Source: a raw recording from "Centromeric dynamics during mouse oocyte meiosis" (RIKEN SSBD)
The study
The collection holds confocal time-lapses of mouse oocytes in meiosis, about SUMO, PIAS ligases, Sgo2 and PP2A at centromeres, and about centromeric cohesion.

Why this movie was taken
It is one of several recordings of Sgo2+/+ oocytes expressing mNeonGreen-PIAS1(dn)-CENP-C. PIAS1(dn) is the dominant-negative C350S form of this SUMO ligase; CENP-C targets it to kinetochores. Other recordings use mNeonGreen-CENP-C without PIAS1(dn), presumably as the comparison. Left panel: green is the fusion, magenta is H2B-mCherry (chromosomes), as a maximum projection of 21 planes 1.2 µm apart, so depth is lost and objects at different depths can overlap. Right panel: transmitted light, middle plane only. The field is 30 µm (0.068 µm per pixel). There are 299 frames, about 1.81 min apart, from 0 to 538.6 min; the stage at time 0 is not recorded. Missing frames (136) are black. Jumps of the whole field are probably microscope re-centring. Images are smoothed (gamma 0.8), contrast is fixed per channel for this movie alone, and bleaching is uncorrected.
Question the movie was meant to answer (inferred): with dominant-negative PIAS1 targeted to kinetochores, how do the chromosomes and the kinetochore signal behave over time during oocyte meiosis?

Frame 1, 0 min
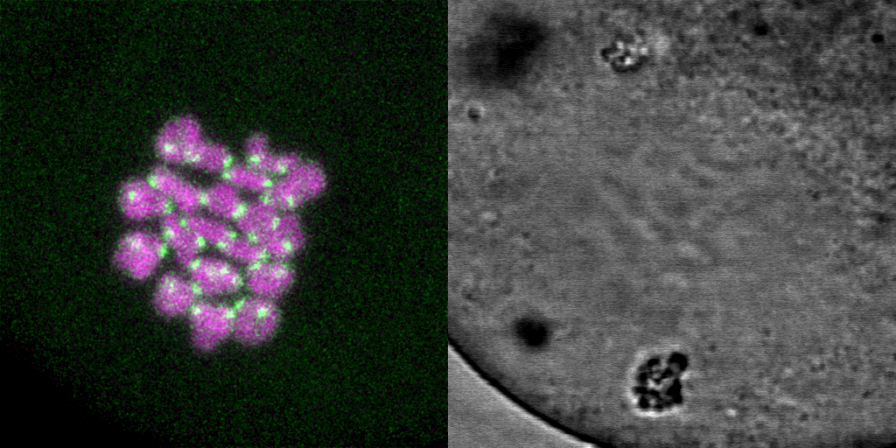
The subject is a mouse oocyte in meiosis, probably in late prometaphase or metaphase I. At this stage, 20 bivalents, each a pair of homologues joined by crossovers and arm cohesin, are handled by a spindle that has no centrosomes. Normally the paired sister kinetochores of each homologue act as one unit, so homologues are pulled toward opposite poles. At anaphase I separase cuts arm cohesin, while Sgo2 and PP2A protect cohesin at centromeres, keeping sisters together until meiosis II. Here CENP-C carries catalytically dead PIAS1 to the kinetochores, which should interfere with local SUMO addition. The test is whether alignment, segregation or centromeric cohesion suffers; endogenous Sgo2 is present.

The chromosomes are already condensed into separate, plump bodies, gathered in an array about 15 by 16 µm. They do not appear as a compact plate, perhaps because the array is viewed obliquely. The fusion forms discrete spots, so it has reached the kinetochores. Several bodies carry spots at opposite ends, as expected of bivalents with homologous kinetochores facing apart, and many of these long axes run roughly parallel, suggesting spindle forces already act on them. No nuclear envelope is visible, and the surrounding cytoplasm is granule-poor and faintly streaked, probably the spindle region, although microtubules are unlabelled. Overlap in the projection prevents a reliable count.

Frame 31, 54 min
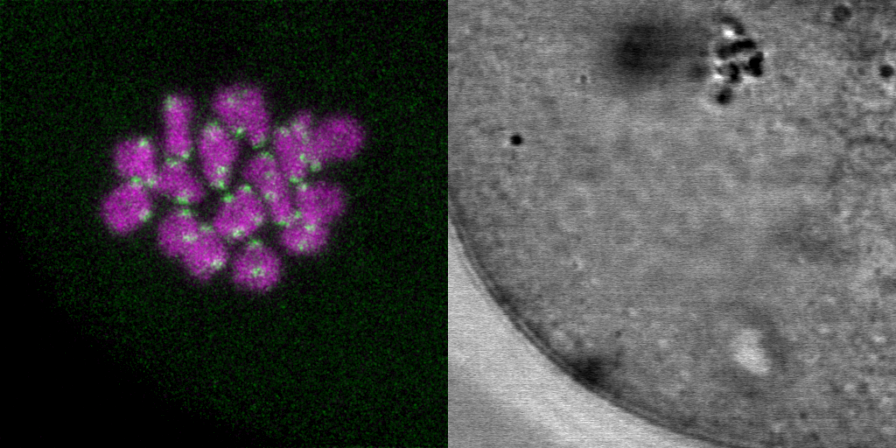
The oocyte is probably in late prometaphase or loosely aligned metaphase I: every chromosome body remains whole, and no homologues have been pulled apart. The bivalents turn together. At 13–14 min they foreshorten into rounder bodies whose paired kinetochores lie close together, as if the spindle had tipped toward the viewer, and then they lengthen again. By 54 min their long axes have swung by well over 45°, with neighbours largely keeping their order. A slender bivalent at the edge, with kinetochores at both ends, turns with the rest. Such concerted turning suggests that the spindle as a whole rotated rather than each bivalent reorienting alone, although rolling of the oocyte could contribute.

The array is now about 18 by 14 µm, slightly broader across the bivalent axes, with clear gaps between bodies. Several bivalents keep kinetochores at opposite ends, consistent with tension between homologues. They lie at different levels along the probable spindle axis, but an oblique view could produce this too. The fusion persists at kinetochores; its spots have dimmed by about a third while the cytoplasmic signal has dimmed as well, so bleaching is likely. A control oocyte expressing CENP-C without PIAS1(dn) holds a similarly spaced array for hours before anaphase I, so this looseness is not evidence of a PIAS1(dn) defect.

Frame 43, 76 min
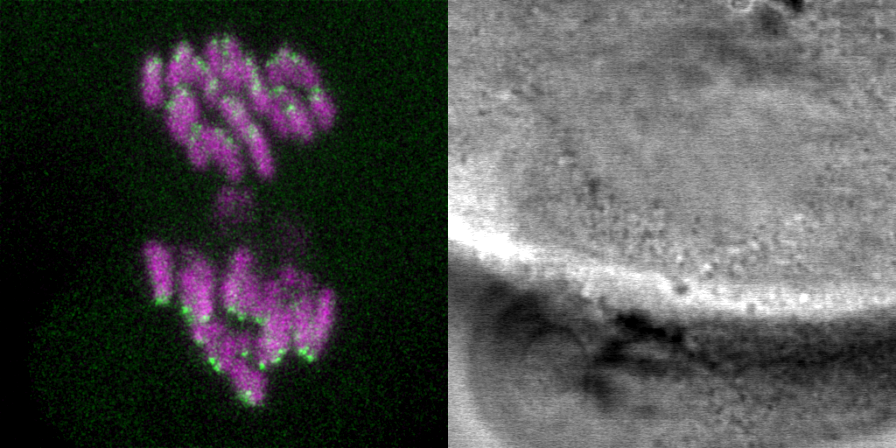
The oocyte has gone through anaphase I: between about 65 and 72 min its bivalents separate into two sets moving apart along the bivalents' long axes. By 76 min the sets span about 25 µm. Probably APC/C has destroyed securin and freed separase to cut arm cohesin. In both sets most kinetochores lead and arms trail. Neighbouring fusion spots travel together at chromosome ends, consistent with sisters still joined and centromeric cohesin protected, although individual pairs cannot be verified. PIAS1(dn) has evidently not blocked anaphase I.

One set has moved to the cortex, where the oocyte is bulging, probably beginning first polar body extrusion; abscission is not shown. Two dim H2B patches without clear kinetochore spots lie between the sets. They follow stretched chromosomes that still bridged the sets at 70 min, so they are probably trailing chromosomes passing near the edge of the imaged depth.

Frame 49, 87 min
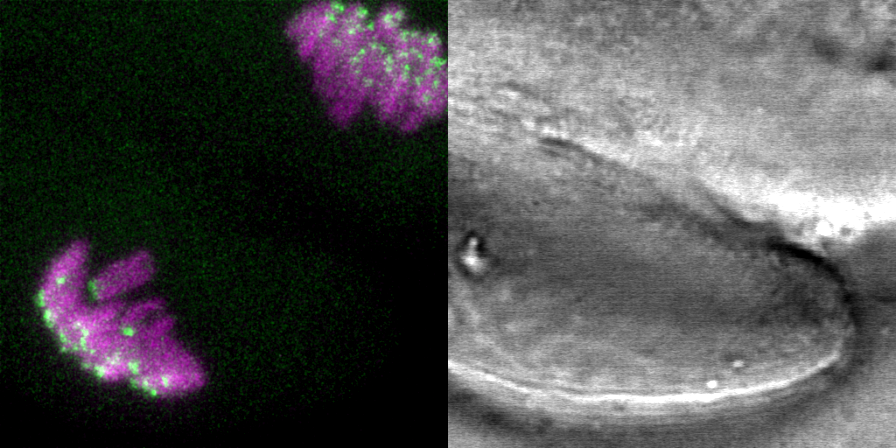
The oocyte is in late anaphase I to telophase I, dividing into a large cell and a first polar body. The two sets draw further apart, from about 14 to 24 µm between centres, while their chromosomes keep their length, so the spindle is probably elongating (anaphase B). The line joining them turns by roughly 40°. Beside the cortical set the bulge has enlarged, and a cleft cuts in from one side between it and the oocyte, probably the cytokinetic furrow; closure is not shown.

Both sets pack more tightly, the cortical one into a crescent with most kinetochores outermost. One chromosome at its inner edge carries two adjacent fusion spots at its leading end; a neighbour shows parallel arms converging near a spot. These look like dyads that lost arm cohesion but remain joined at the centromere, at least despite kinetochore PIAS1(dn).

The dim patches at 76 min were probably trailing chromosomes near the edge of the imaged depth: refocusing revealed this dyad, with none left mid-spindle.

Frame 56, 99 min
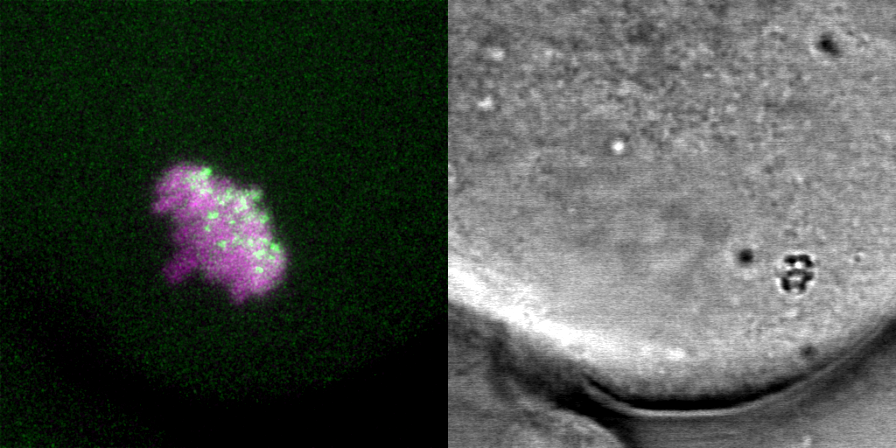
The oocyte is completing meiosis I, and the chromosome set it has kept is compacting beside the new polar body. The field now centres on this set rather than the cortical one. Its kinetochores still face the oocyte interior and its arms trail toward the polar body, the same polarity as the inner set before. The dyads pack into a mass about 10 by 6 µm, about 10 µm from the cortex, with only a few arms protruding, probably because the spindle is reorganising after anaphase.

The cytoplasm of oocyte and polar body now looks separated by a dark cleft in the middle plane, so the furrow has probably deepened, though abscission is not shown.

The chromosomes remain condensed, with no visible nucleus. In mouse oocytes generally, rising cyclin B–CDK1 activity takes them directly into meiosis II. The fusion stays on kinetochores, so PIAS1(dn) remains in place, but crowding hides whether sister spots are still paired.

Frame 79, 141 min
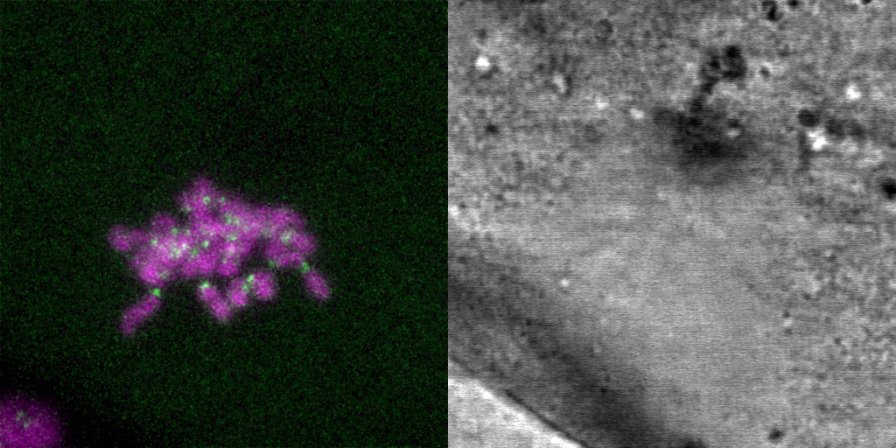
The oocyte is going straight into meiosis II, probably prometaphase II, as new microtubules capture the dyads. Until about 114 min the retained set kept its anaphase polarity, a compact crescent with kinetochores toward the oocyte interior. From about 119 min it broadened, by 127 min kinetochores lay throughout it, and now condensed bodies spread over about 15 by 10 µm with no common polarity or plate. No nucleus has formed, consistent with sustained CDK1 activity.

Cohesion is becoming testable. Two rods at the edge of the array each carry a fusion spot at the end nearest the mass, as expected for telocentric mouse chromosomes. Each could be a prematurely separated single chromatid, or one arm of a dyad whose sister is hidden in the mass. The projection cannot decide, so loss of cohesion is not shown.

The fusion spots are fainter than at 114 min, perhaps from bleaching or loosening of the cluster. Part of a smoother chromatin mass beyond a dark gap is probably in the polar body.

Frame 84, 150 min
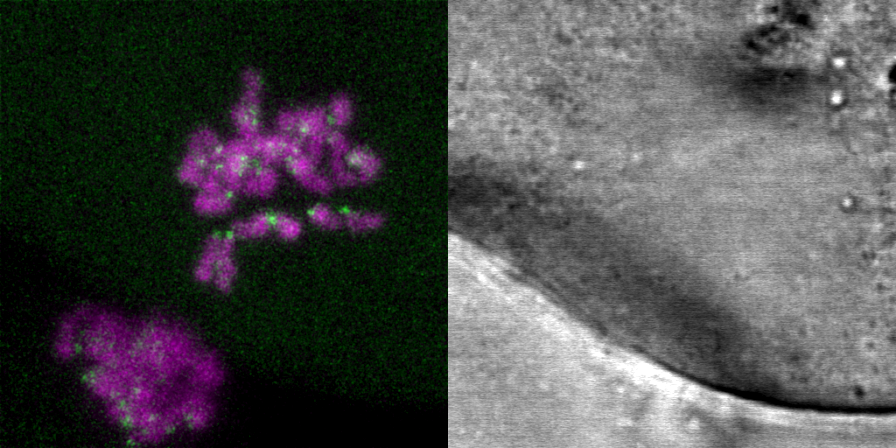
The oocyte remains in prometaphase II. Its dyads are still spreading into a loose array without a plate, probably as microtubules capture and shuffle them. Several chromosomes on the side facing the polar body now lie in a row, separated from the main group, while an arm protrudes on the opposite side.

This gives the clearest view yet of sister pairing. The chromosome nearest the polar body has two fusion spots about 0.9 µm apart at one end and two arms beyond them, as expected of a telocentric dyad still joined at its centromere. Another carries a spot between arms pointing in opposite directions, also compatible with joined sisters. These argue against wholesale loss of centromeric cohesion despite kinetochore PIAS1(dn). At the row's far end, however, two spots remain over 2 µm apart, as at 141 and 143 min. They could mark a stretched dyad, two single chromatids or overlapping dyads.

The polar-body chromatin forms a broader, smoother mass outside the oocyte boundary, with few distinct kinetochore spots.

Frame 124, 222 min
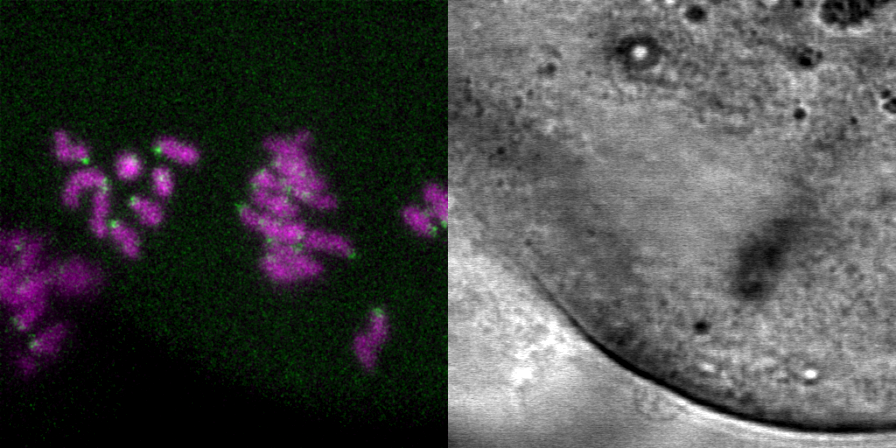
The oocyte is assembling a meiosis II spindle, but its chromosomes have split into a plate and outlying groups, and centromeric cohesion now looks partly lost. The array loosens by 163 min and by 174 min scatters over about 24 by 13 µm. Scattering alone may be normal: a control oocyte expressing CENP-C without PIAS1(dn) scatters at a similar time after anaphase I, then regathers into one mass. Here regathering is incomplete. By 222 min a plate-like mass lies in the granule-poor zone, probably aligned dyads under balanced pull, but about eight bodies cluster some 11 µm away toward the polar body, and a few others lie on the plate's far side.

Several outliers are rods with one fusion spot at one end, more slender than the two-armed dyad at 150 min. They are probably single chromatids; without a sister to oppose the pull, they would drift poleward. One curved body beside a straight arm could still be a dyad, and others may hide an overlapping sister. Anaphase II is unlikely because the plate remains, so any cohesion loss is partial. It fits impaired protection under PIAS1(dn), though separase control could also be at fault.

The polar-body set loosens too: by about 174–190 min separate condensed bodies with fusion spots appear in it.

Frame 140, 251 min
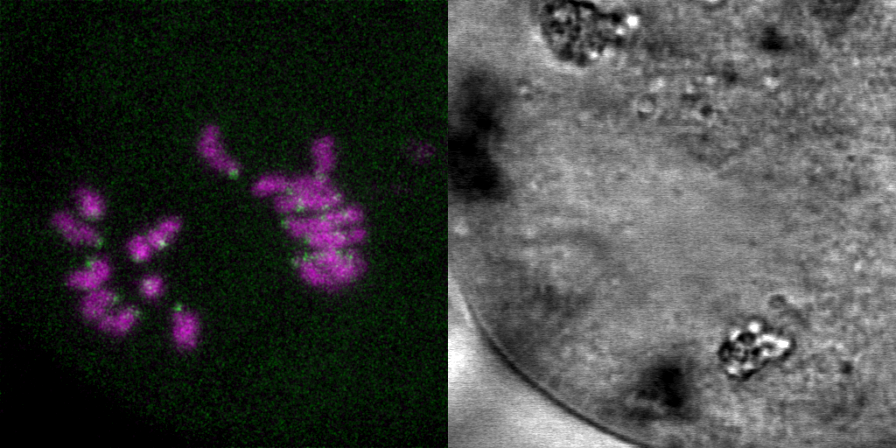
The oocyte remains in meiosis II with its chromosomes in two populations, and the outlying group looks increasingly like chromosomes attached to only one spindle pole. About nine bodies move from a loose cluster into an arc near the cortex, while the gap to the plate widens from about 11 to 14 µm. By 237 min most of their kinetochores face the inside of the arc and their arms point outward, as expected if microtubules hold them around a pole, although the pole is unlabelled. Single chromatids would behave this way, but intact dyads with both sisters facing one pole could too; one pair of bodies meeting near fusion spots may be such a dyad.

The plate becomes tighter, with parallel chromosomes side by side, so anaphase II has not begun. One rod stays between the groups, its kinetochore toward the plate. The far-side outliers persist until 237 min and are then mostly gone; whether they joined the plate or left the imaged volume is unclear.

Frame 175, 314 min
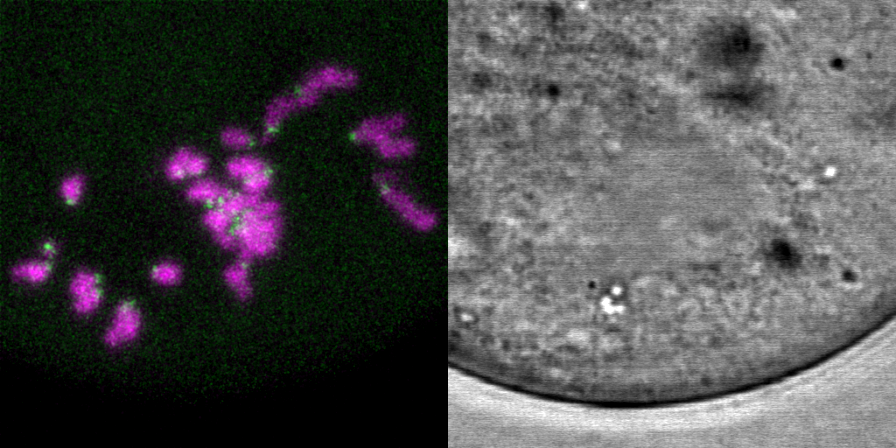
The oocyte is still in meiosis II with a central mass, but it now clearly has chromosomes gathered toward both ends of the probable spindle, supporting partial loss of sister cohesion. Far-side bodies reappear from about 257 min, so those missing at 251 min were probably outside the imaged volume. Between 296 and 304 min several form a rosette, with kinetochores converging and arms pointing outward, as expected around a spindle pole.

Single rods also reach from the plate toward that pole, kinetochore first, at 282 and 293 min. Chromatids may therefore be escaping one at a time as their centromeric links fail, although the paths are too sparse to exclude movement toward the plate. A separase-driven anaphase II should split the plate more synchronously.

By 314 min the mass looks smaller and more irregular; its shorter, brighter bodies suggest partly end-on viewing. A two-armed body with one kinetochore end could still be a dyad. Whether PIAS1(dn) causes this still needs controls carried this far into meiosis II.

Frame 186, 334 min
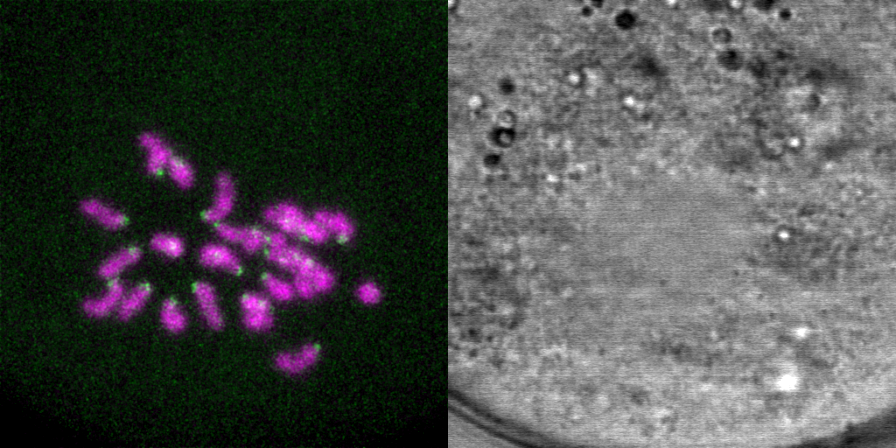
The oocyte is still in meiosis II, and its chromosomes remain divided between a pole-associated group and a residual central mass. The pole group now forms the clearest rosette so far: about nine or ten rods surround an open space, most with kinetochores facing in and arms out, as expected if microtubules from one unlabelled pole hold them. Many are slender with fusion signal at only one end, which favours single chromatids, although a hidden sister or a dyad attached to one pole remains possible.

About six bodies lay in this group at 314 min. By 327 min they belong to an arc reaching the central mass, and at 334 min a curved rod beside the mass also points its kinetochore into the rosette. More chromatids may have escaped poleward, but spindle tilt or a shift in imaged depth probably contributes: the opposite outliers fade at 327 min and are back by 329 min.

Roughly 20 or more bodies are distinguishable, too near the 20 expected dyads to prove separation. The mass is looser but has not split into two sets, so synchronous anaphase II is still not shown.

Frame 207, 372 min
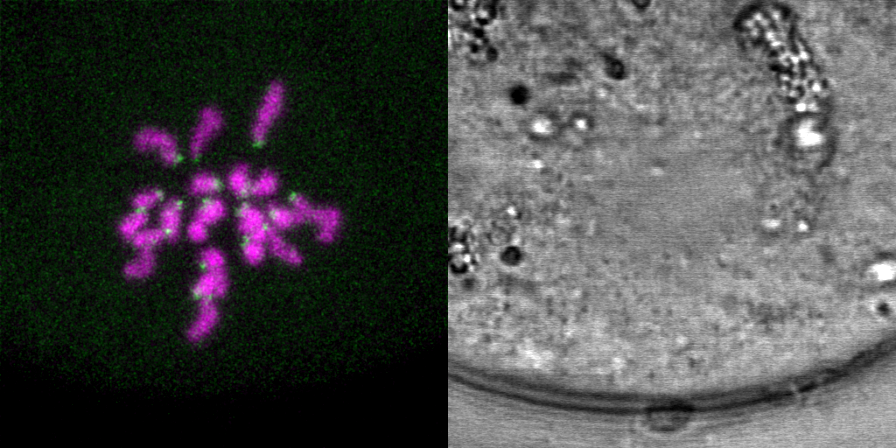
The oocyte is still condensed in meiosis II, but its chromosomes no longer form a recognisable plate with a separate pole group. By 360 min peripheral rods partly encircle a central mass, and at 372 min three near one edge point their kinetochores inward and arms outward. The spindle has probably tilted toward the viewing axis, superimposing polar and central chromosomes; spindle shortening or loss of bipolarity could look similar. The smaller spread therefore does not show that escaped chromosomes have returned to the plate.

The three slender rods, dimmer in H2B than most central bodies and with fusion signal only at their inner ends, remain good candidates for single chromatids. By contrast, a V-shaped body at the edge of the mass keeps fusion spots near its vertex at both 360 and 372 min, as expected of a dyad joined at its centromere, although two overlapping chromatids are possible. Cohesion loss thus still looks partial. No two sets move apart, so synchronous anaphase II is not shown, while PIAS1(dn) remains on kinetochores.

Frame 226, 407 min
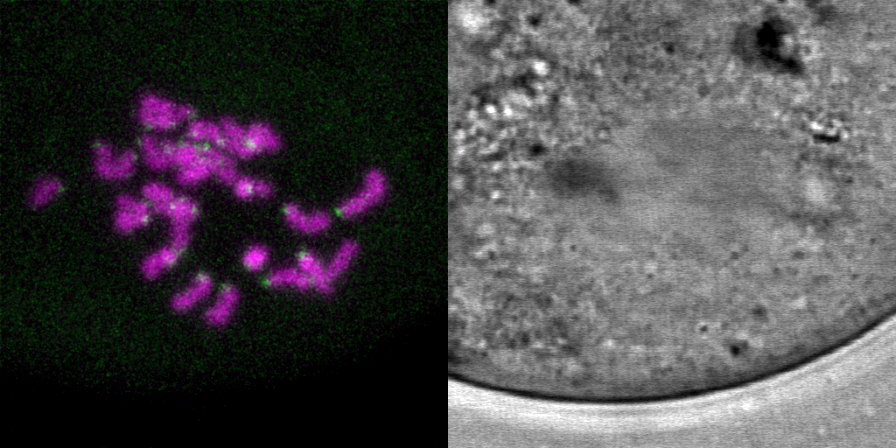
The oocyte is still in meiosis II, and its spindle seems to have passed through a nearly end-on view and tipped back, bringing the pole group back into sight. At 378 min the chromosomes fan out radially, many central ones foreshortened. By 396 min rods form an arc on the cortical side of a dense mass, and by 407 min about eight bodies curve round an open space, most kinetochores facing in and arms out, as before 360 min. This favours spindle tilt over collapse of bipolarity at 372 min, because the same organisation returns rather than two new sets forming.

Faint far-side bodies also reappear, and the one clearest at 407 min points its kinetochore toward the mass, compatible with a second, unlabelled pole beyond it.

The spread at 378 min resolves roughly two dozen bodies, slightly more than 20 intact dyads would give. That supports some single chromatids, although separated arms could inflate the count. The residual mass persists, so synchronous anaphase II is still not shown.

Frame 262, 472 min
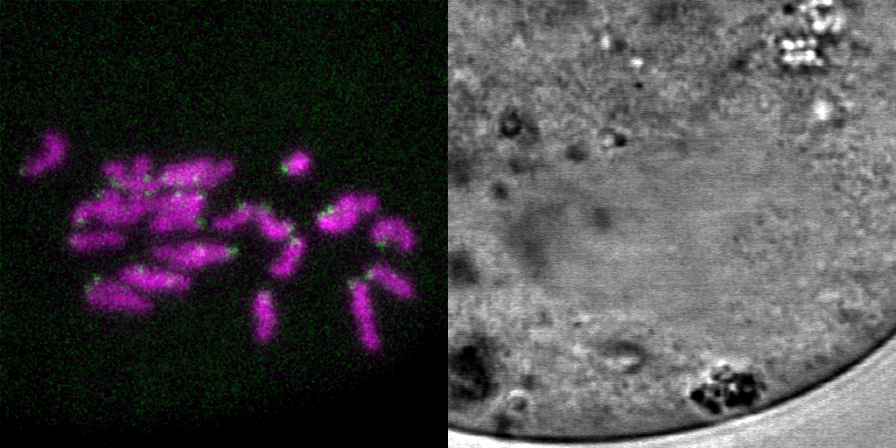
The oocyte is still in meiosis II without a synchronous anaphase II, and one pair of arms near the probable pole comes apart. From 428 to 434 min two arms form a V whose kinetochores lie about 0.6–0.7 µm apart, as expected of a dyad joined at its centromere. The spots then move apart over successive frames, to 1.3 µm at 437 min and 2.4–2.9 µm by 441–445 min, when two separate rods remain, each with its own kinetochore. A centromeric link may have failed here. However, the spots were slightly further apart at 425 min and the arms cannot be followed back to one body, so two chromatids could have met and parted.

The main group now looks less like a metaphase plate and more like rods drawn out along the spindle axis. At 439 min the mass curves around an open space. From 450 min its bodies lie parallel, and at 472 min at least one elongated body has its kinetochore at the end facing the pole group, as expected of chromatids pulled from one side, although dyads seen edge-on could look similar.

The pole group is rearranged repeatedly, partly by spindle tilt, and by 472 min about nine bodies again converge their kinetochores on an open space. A far-side body, perhaps not the one seen at 407 min, points its kinetochore away from the mass.

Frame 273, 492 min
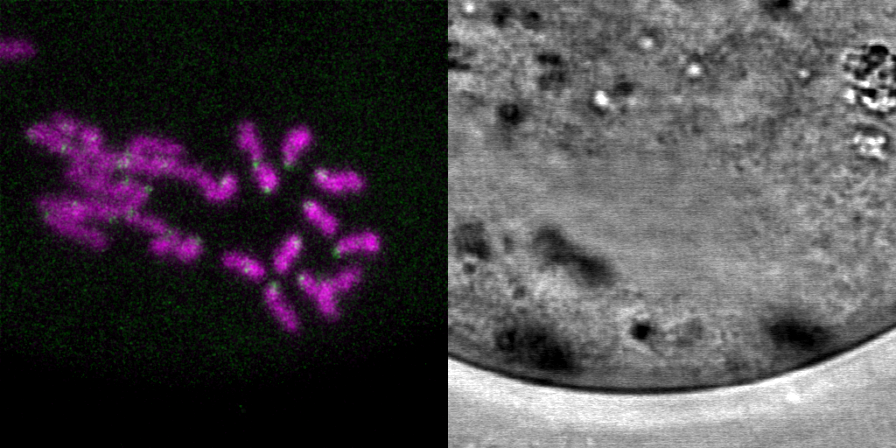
The oocyte is still in meiosis II, and a second pair of arms in the pole group opens, again suggesting that sister chromatids come apart one pair at a time. A plump body at 472 min, with fusion spots about 0.5 µm apart, appears as a V by 481 min, its two arms meeting at adjacent spots, as expected of a dyad. It then opens into two rods, each with its own kinetochore; the spots are about 1 µm apart at 484 min, 1.6 µm at 488 min and 2.5–3 µm by 490–492 min. Centromeric cohesion may have failed in a dyad attached to one pole, though two overlapping chromatids separated by spindle tilt could look the same.

Near the central mass, a rod close beside a neighbour at 481 min is separate by 484 min and reaches the rosette's edge by 492 min, kinetochore leading, the best candidate so far for poleward escape. Other rods trail from the mass with kinetochores toward the rosette, now about eleven bodies. The mass has not split synchronously.

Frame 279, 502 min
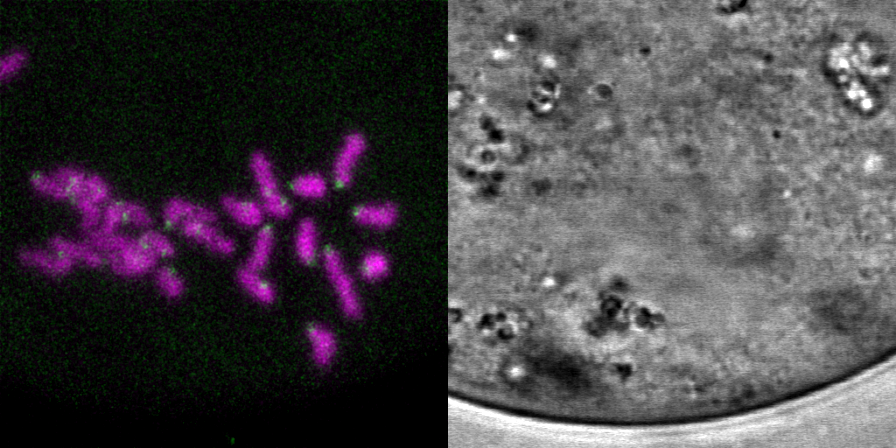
The oocyte remains in meiosis II, with chromosomes still held at the pole-side rosette and no synchronous anaphase II.

Another possible sister separation appears at the rosette's outer edge. A body with diverging arms has fusion spots about 1 µm apart at 493 min; by 497 min a slender rod lies beside a shorter body, and at 502 min two bodies about 5 µm apart each carry their own kinetochore, although the missing frames between leave their identity unsure. This fits centromeric cohesion failing under PIAS1(dn), but elsewhere in the rosette two rods already apart at 492 min come together, form a V and then cross, so overlap can mimic a dyad. The pair that opened by 492 min, by contrast, stays about 3 µm apart through 497 min.

A rod between mass and rosette keeps its kinetochore leading and probably reaches the rosette by 502 min. On the mass's far side, two rods extend kinetochore-outward at 495 min, supporting pull toward a second, unlabelled pole, though they lie closer to the mass by 502 min. One rosette rod turns end-on and then points its kinetochore the opposite way, so orientations there are not fixed.

